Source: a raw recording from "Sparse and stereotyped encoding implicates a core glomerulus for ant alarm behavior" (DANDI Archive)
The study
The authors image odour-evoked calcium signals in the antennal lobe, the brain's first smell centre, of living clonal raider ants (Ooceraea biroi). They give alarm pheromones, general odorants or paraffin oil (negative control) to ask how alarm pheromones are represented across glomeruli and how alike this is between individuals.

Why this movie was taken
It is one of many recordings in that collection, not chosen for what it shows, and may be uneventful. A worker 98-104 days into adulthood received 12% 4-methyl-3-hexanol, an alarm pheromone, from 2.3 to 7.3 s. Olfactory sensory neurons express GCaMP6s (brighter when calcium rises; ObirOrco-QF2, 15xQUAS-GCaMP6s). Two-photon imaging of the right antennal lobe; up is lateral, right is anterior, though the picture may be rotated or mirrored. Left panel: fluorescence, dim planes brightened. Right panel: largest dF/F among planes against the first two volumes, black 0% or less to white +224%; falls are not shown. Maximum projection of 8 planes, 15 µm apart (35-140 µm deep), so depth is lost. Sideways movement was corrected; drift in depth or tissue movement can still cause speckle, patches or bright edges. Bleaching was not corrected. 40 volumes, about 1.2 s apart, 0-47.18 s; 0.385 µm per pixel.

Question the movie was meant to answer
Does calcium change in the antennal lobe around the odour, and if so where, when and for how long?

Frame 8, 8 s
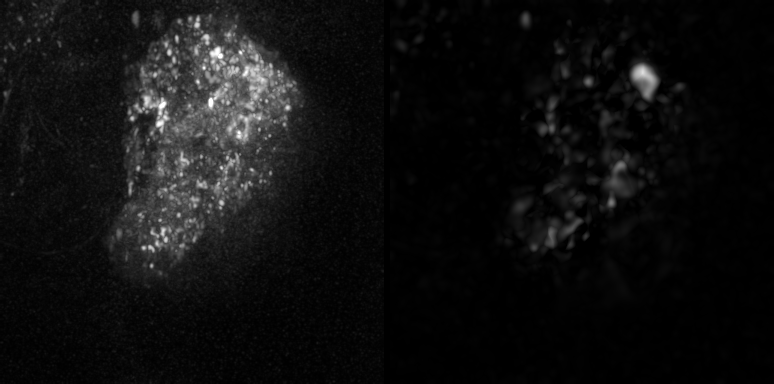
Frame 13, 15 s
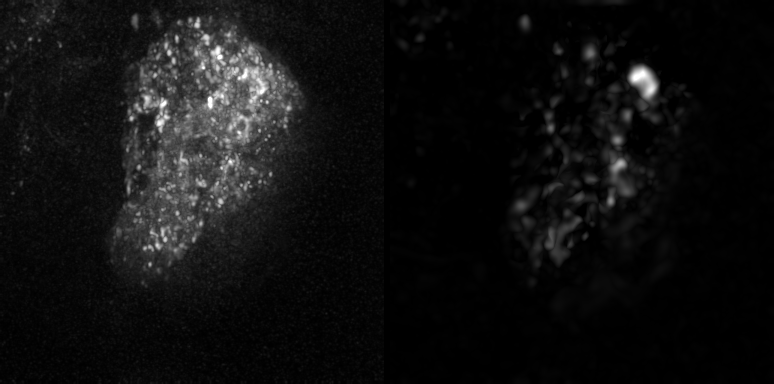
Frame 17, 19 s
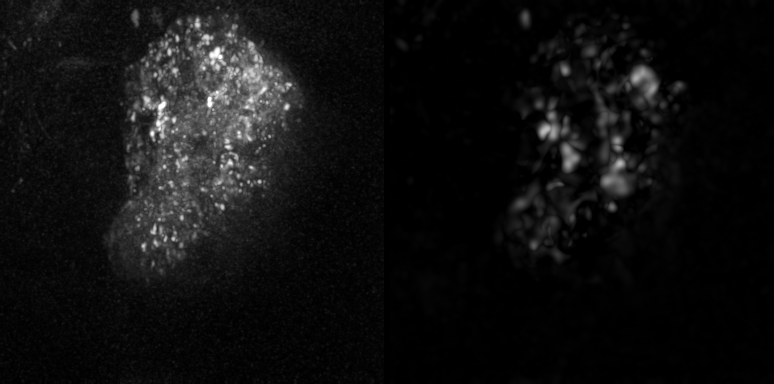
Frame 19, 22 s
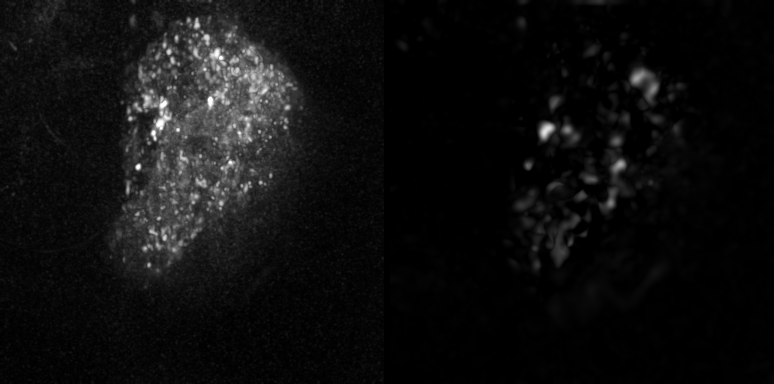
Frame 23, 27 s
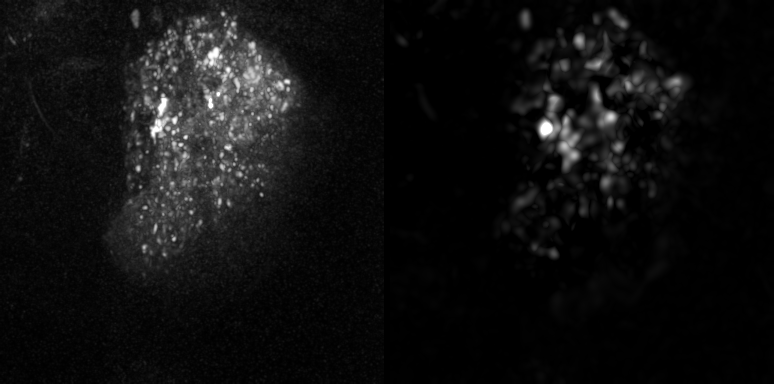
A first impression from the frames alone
Pheromone input arrives about 5 s after valve opening and outlasts the pulse by about 18 s in one compact glomerulus. The patch is barely visible at 7 s, intense at 8 s, near maximal at 10-15 s, and still recognisable in the same place at 24-25 s, after a nominal pulse of 2.3-7.3 s. Most of the calcium signal therefore falls after the pulse. GCaMP6s decay alone is unlikely to explain this. Long receptor-neuron firing, slow terminal calcium clearance, or odour that arrives late and lingers could each do so. If it is neuronal, a brief alarm signal would become a long-lasting input. The delivery explanation is not excluded and could account for both the lateness and the persistence.

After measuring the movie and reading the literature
Late, slow-fading alarm-odour signal in one ant glomerulus
In 4 of 4 recordings of one alarm odour at 12% (three ants), a small spot in the ant's smell centre lit up about 4 to 5 seconds after the nominal start of a 5-second puff and took about 20 seconds or more to fade; slow odour delivery and clearing is the likeliest cause, but the odour itself was not measured in what we could see.

Untested first: no odour trace, spikes or solvent movie was available, so the cause of the timing is not shown.

The patch is real. One compact spot near the broad end of the lobe stays near baseline through 4.8 s, begins to rise at about 6 s, peaks near 216% at 10.9 s, falls by half at 19.4 s and is still 58-69% at 24-25 s. Its peak clips, but unclipped pixels give the same half-fall, and lobe sites away from responding glomeruli do not approach it. The first reader's times hold, except that onset is nearer 4 s after the valve, and it is the strongest of several patches. One reservation: in the fluorescence panel this patch rises but does not fall back, so its decay rests on the dF/F panel.

The form occurs in 4 of 4 recordings at 12%, three ants. At 0.75% the lag recurs at a weaker spot while the main site barely responds; another alarm compound at 3% gave weak, shorter signals that may start earlier. Claims go no wider than 4-methyl-3-hexanol at 12%.

Fitted delays of 2.75-4.0 s at all nine fitted sites suggest odour travel. The group's later paper expects it: frames 1-5 are baseline 'before calcium responses were typically detected' and area is summed over frames 6-40. If the end is shifted too, the outlast is about 13-14 s rather than 18 s (inference).

The tail is less certain. A delayed pulse with a 10-s exponential fits (R2 0.97); 1-2 s kernels do not, and 4 s is fair (0.88), so sensor or calcium kinetics may contribute. Lingering odour leads: moth work shows tubing smears pulses and blames it for earlier sustained responses. Against it, a lower glomerulus fades more slowly in 2 of 2 12% trials of this ant, single sites differ in tail and onset, and flies can show receptor-specific prolonged firing and prolonged axonal calcium after sharp pulses. But that ordering is not reproduced clearly in either other ant, and a test for one odour curve with static readout was undone by one volume of timing uncertainty.

Projection over eight planes, a two-volume baseline and 1.2 s volumes could shift onset or shape the tail, but did not make such a patch at null sites.

The source paper could not be opened. The follow-up's Fig. 3C caption says it plots time series including the earlier 90-day-old ants beside the 5-s bar, so the time course is probably already visible there. Observation confirmed; prolonged neural input not established; ordinary for this preparation.

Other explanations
(1) Sustained receptor-neuron firing or slow receptor deactivation, as main cause: about 0.17. For: unequal fading between glomeruli in 2 of 2 12% trials of this ant; known in fly Or42b, where half a second of odour gives minutes of firing and a delivery residue was judged less likely. Against: ordering absent in 0.75% data (not testable at that site) and not kept in the 2 other ants; hysteresis test inconclusive; no spikes or odour trace. (2) Slow axonal calcium or GCaMP6s alone: about 0.13 for the tail. For: large signal, slow sensor. Against: kernels of 1 and 2 s fit poorly (R2 0.62, 0.73), 4 s is fair (0.88 here, 0.94 and 0.91 in two other main patches) against 0.96-0.97 at best, so a moderately slow sensor is not firmly excluded; it cannot make the late start. (3) Depth or tissue movement, or the projection: about 0.03. For: the left panel at this patch does not fall back, and frame-to-frame speckle is present elsewhere. Against: null sites, repeat at the registered site (139%), same form in two other ants. (4) Air-switch response: about 0.05. No paraffin movie; the follow-up states ants were confirmed to have constant baseline under paraffin oil; the site responds far less at 0.75%.

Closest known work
Nearest, PMC11265976 (opened, passages): same species, sensor and approach, 5-s odour; analysis windows match the lag here; slower decline noted for 3-hexanone in PG_b of old ants; differs in concentration (48% or 3%), and persistence is not discussed as a finding in the passages read. What is left as new: only numbers for lag and fade at 12% in 4 movies. PMC2841603 (opened, passages): Camponotus fellah projection neurons return to baseline over several seconds after 1-s odours; different cells, dye, species. PMC11449909 (opened, passages): odour sticks to tubing; sustained moth pheromone responses attributed to delivery, some persisting activity thought physiological; spikes. PMC5960692 (opened, passages): fly receptor-neuron axons show 'prolonged' calcium after PID-checked near-rectangular pulses. PMC4735300 (opened, passages): receptor-specific prolonged firing of Or42b after some odorants.

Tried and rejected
Sideways motion: rejected. Depth drift: made unlikely by null sites and repeats, not directly testable without planes. Clipping as cause of the slow fall: rejected here (19.4 s on unclipped pixels), but it does lengthen half-falls on the disc measure in the other three 12% movies. Uniqueness of the patch: rejected. Glomerulus-specific fading as a stereotyped trait: 2 of 2 trials in this ant, 0 of 2 clearly in other ants on matched measures (in 15992034 the unclipped half-falls are 15.7 vs 18.1 s but the disc half-falls reverse, 20.6 vs 18.1 s; in 16002957 the main patch is slower on both), glomerulus identities uncertain. Static-readout (hysteresis) test: run, inconclusive. Left panel as a decay check: fails for this patch, works in other movies.
Could the processing have made it? Max projection over 8 planes mixes depths, biases dF/F upward and hides falls; two-volume baseline and uncorrected bleaching add error; each volume spans 1.2 s, so plane timing is uncertain by that much. These can create speckle and shift onset by about one volume, and could alter the tail, but null sites do not produce a patch of this size and timing.

